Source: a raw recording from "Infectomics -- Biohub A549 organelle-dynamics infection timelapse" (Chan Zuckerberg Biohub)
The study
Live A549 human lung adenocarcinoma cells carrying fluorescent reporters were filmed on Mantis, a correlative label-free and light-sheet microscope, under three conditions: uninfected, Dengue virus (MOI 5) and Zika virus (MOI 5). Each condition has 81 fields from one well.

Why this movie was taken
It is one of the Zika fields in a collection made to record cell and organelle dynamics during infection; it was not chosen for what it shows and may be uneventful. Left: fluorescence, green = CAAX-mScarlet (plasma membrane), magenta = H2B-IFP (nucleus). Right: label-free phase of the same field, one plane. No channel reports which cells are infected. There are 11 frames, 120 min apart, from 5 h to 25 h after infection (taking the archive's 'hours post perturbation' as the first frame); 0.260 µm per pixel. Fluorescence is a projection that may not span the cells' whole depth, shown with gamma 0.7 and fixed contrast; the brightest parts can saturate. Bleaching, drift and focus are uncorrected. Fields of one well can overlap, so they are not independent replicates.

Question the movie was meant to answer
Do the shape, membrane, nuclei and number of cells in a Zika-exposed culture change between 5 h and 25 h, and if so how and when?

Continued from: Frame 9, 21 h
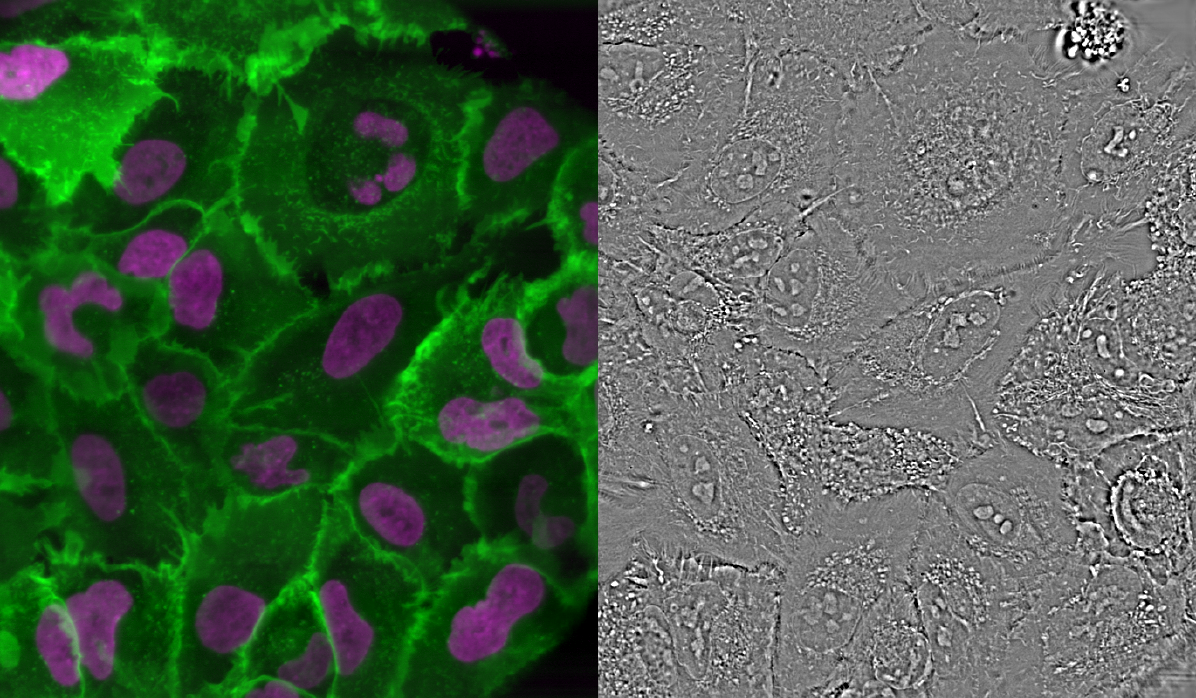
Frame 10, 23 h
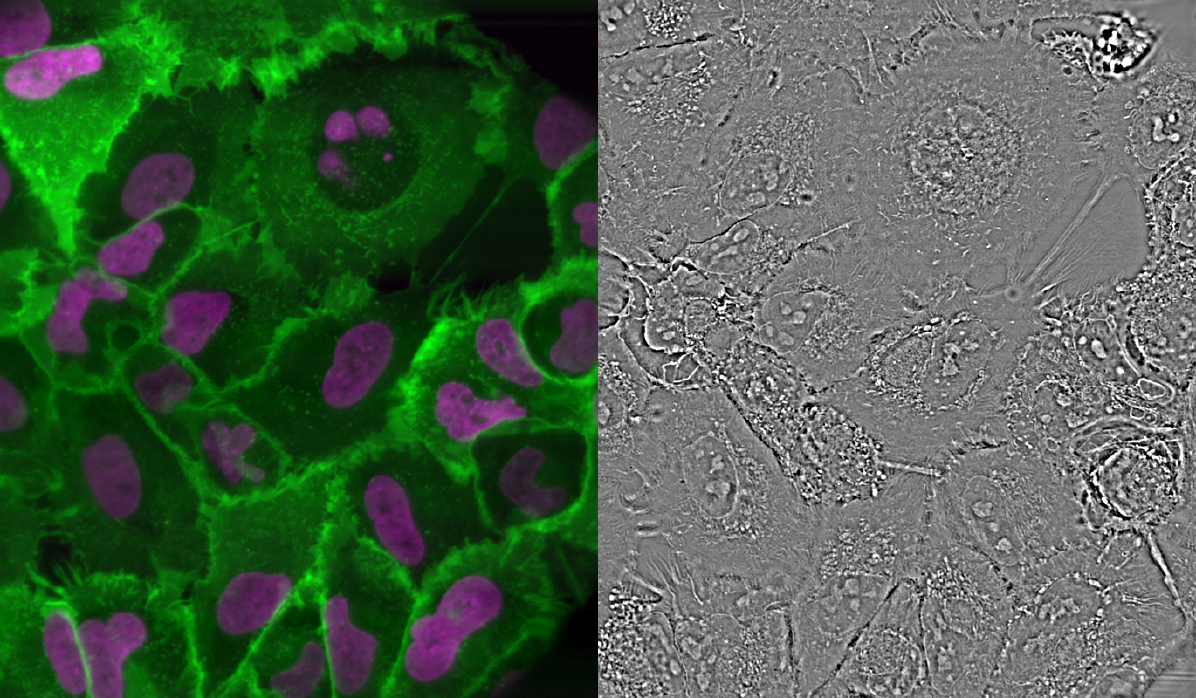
A discrete compartment is growing beside the nucleus in several cells. In the central cell with the oval nucleus, a finely granular zone about 12 µm across, rimmed by coarse granules, now indents the nuclear face beside it. The horseshoe-nucleus cell holds a similar, smaller zone in its nuclear hollow and has become compact. In other work, Zika replication vesicles collect on one side of the nucleus at the centrosome, in about 80% of infected A549 cells by 24 h [PMC13288479]. These zones have the expected place and timing, so infection is probable in these cells, but no viral marker tests it.

Other granule-rich cells are contracting. The central granule-packed one has drawn into a narrow body with a taut retraction tether, while its nucleus has folded more deeply. A new CAAX-mScarlet ring, about 8 µm wide, surrounds a dark lumen near the horseshoe-nucleus cell, probably a large macropinosome or a pocket between cells; plasma-membrane marker on its rim argues against an ER-derived vacuole.

The multinucleate cell's right neighbour has moved away, opening a gap spanned by retraction fibres. Two of its H2B lobes are now rounded side by side, with the small body clearly apart. The binucleate cell's rounded neighbour is thicker, with its C-shaped nucleus unfragmented. The dead cell persists as refractile remains, with its H2B reduced to a few faint specks.

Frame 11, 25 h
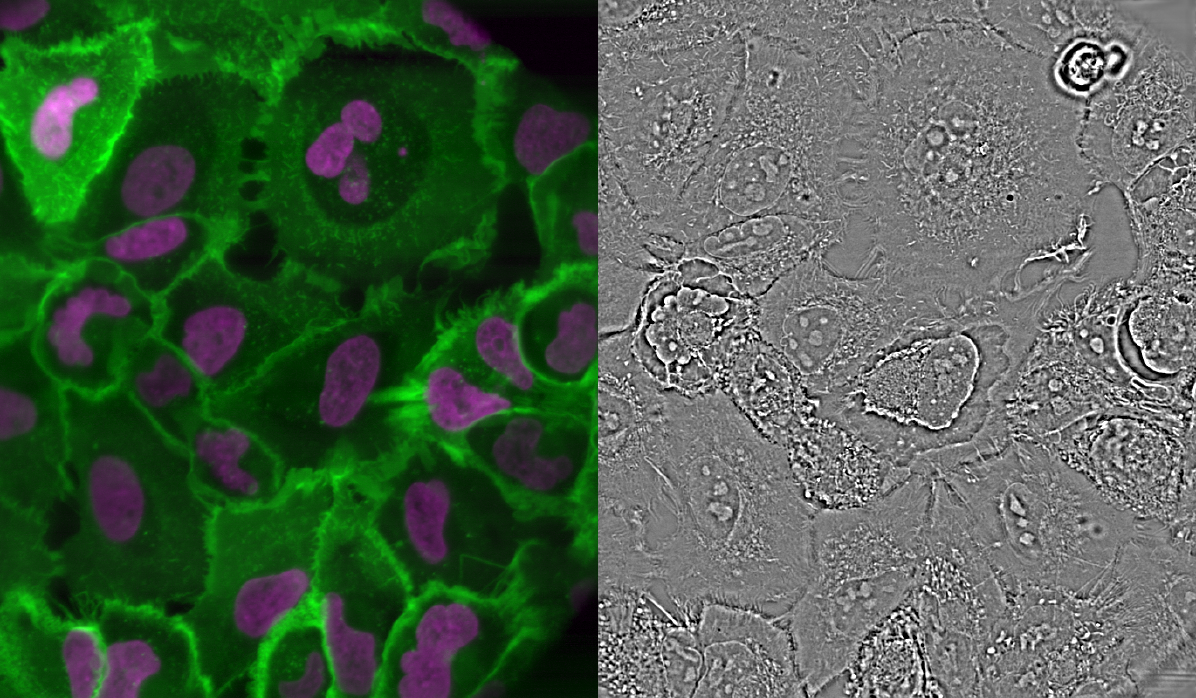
The nucleus and the granular zone beside it now stand out as one raised body in several cells. In the horseshoe-nucleus cell, rounded within a complete CAAX-mScarlet rim, the smooth, rounded bodies in phase coincide with the scalloped H2B outline and some contain nucleoli: most are lobes of the nucleus, not blebs or vacuoles. Its hollow holds a round, finely granular zone about 9 µm across. In the central cell with the oval nucleus, a sharp refractile contour encloses both nucleus and granular zone while the lamella stays spread, and H2B is not condensed. In other work, a microtubule cage encloses the nucleus and clustered replication vesicles of Zika-infected A549 cells [PMC13288479]. Infection is the best explanation, especially as three uninfected fields show no such bodies at this time, but no stain confirms it.

The binucleate cell's rounded neighbour has lost much of its thick halo, so its contraction was partly reversible, yet its nucleus still curves around granular cytoplasm. A neighbour at the right edge has drawn away behind a clear crescent. The multinucleate cell keeps three lobes and its small body, and its right-hand tether has been replaced by ragged membrane, probably after recoil.

By 25 h, most cells remain adherent with intact nuclei. The record contains one clear and one probable division, one probable death and a late, cell-by-cell remodelling around the nucleus.

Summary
A549 cells crawl by actin-driven spreading, hold neighbours and substrate through adhesions, and round up to divide. From 7 to 11 h, they spread lamellae over most of the bare gaps. One cell was in mitosis at 7 h, its completion unseen; another probably divided between 11 and 13 h; a third went from prophase at 17 h to two daughters at 19 h, so division could still finish. A multinucleate cell rearranged its H2B lobes, moved toward ground vacated by a neighbour, and flattened into a broad disc by 19–21 h. From 11 h one cell, and by 19 h a second, had a curved nucleus around granular cytoplasm. By 21–25 h such zones were sharply bounded in at least three cells, indenting the nucleus and forming one raised body with it. Granule-packed cells contracted over the same period. One cell probably died at the upper-right edge by 21 h. Most cells remained spread and adherent at 25 h. No marker reports infection.

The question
Yes, in individual cells. Shape and membrane changed first by spreading (7–11 h), then by contraction of single cells (mainly 21–25 h). The most telling change was perinuclear: a granular zone beside a curved or indented nucleus, first seen at 11 h and sharply outlined at 21–25 h. Three uninfected fields at 25 h show no such bodies. The share of the phase image with strong contrast rose here from about 2 to 10%, against 2–5% throughout in those fields. Of two other Zika fields, one showed the same change with several deaths and the other changed little. An effect of Zika is therefore probable but patchy, and one well per condition cannot exclude well differences. Visible cell number rose only modestly, from roughly 20 to 25, and cells crossing the edges prevent reading this as net growth. The divisions and single death are too few for rates.

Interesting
First, the granular zones are probably viral replication compartments. In other work, Zika vesicles cluster on one side of the nucleus in about 80% of infected A549 cells by 24 h, with a microtubule cage around both [PMC13288479]. My confidence is moderate; a centrosomal pile-up of ordinary organelles could look similar. Score these zones and nuclear concavity blind across all fields, then stain for NS3, double-stranded RNA and tubulin.

Second, the cell with an initially lobed nucleus probably became multinucleate after meeting its neighbour (5–13 h). The third body matches the neighbour's nucleus in size and H2B signal at 11 h, so shared cytoplasm is moderately likely, but fusion is unproven; overlap or engulfment remain alternatives. Mixing differently labelled cells, with faster 3D imaging and a lamin marker, would distinguish these.

Third, similar nuclei accompanied different late shapes. The binucleate cell's neighbour partly flattened by 25 h, while the horseshoe-nucleus cell rounded up with an intact nucleus. I am confident of the contrast, not its cause. Reversible tension or early death could explain it; test with caspase and membrane-integrity reporters, an ER marker, and imaging beyond 25 h.

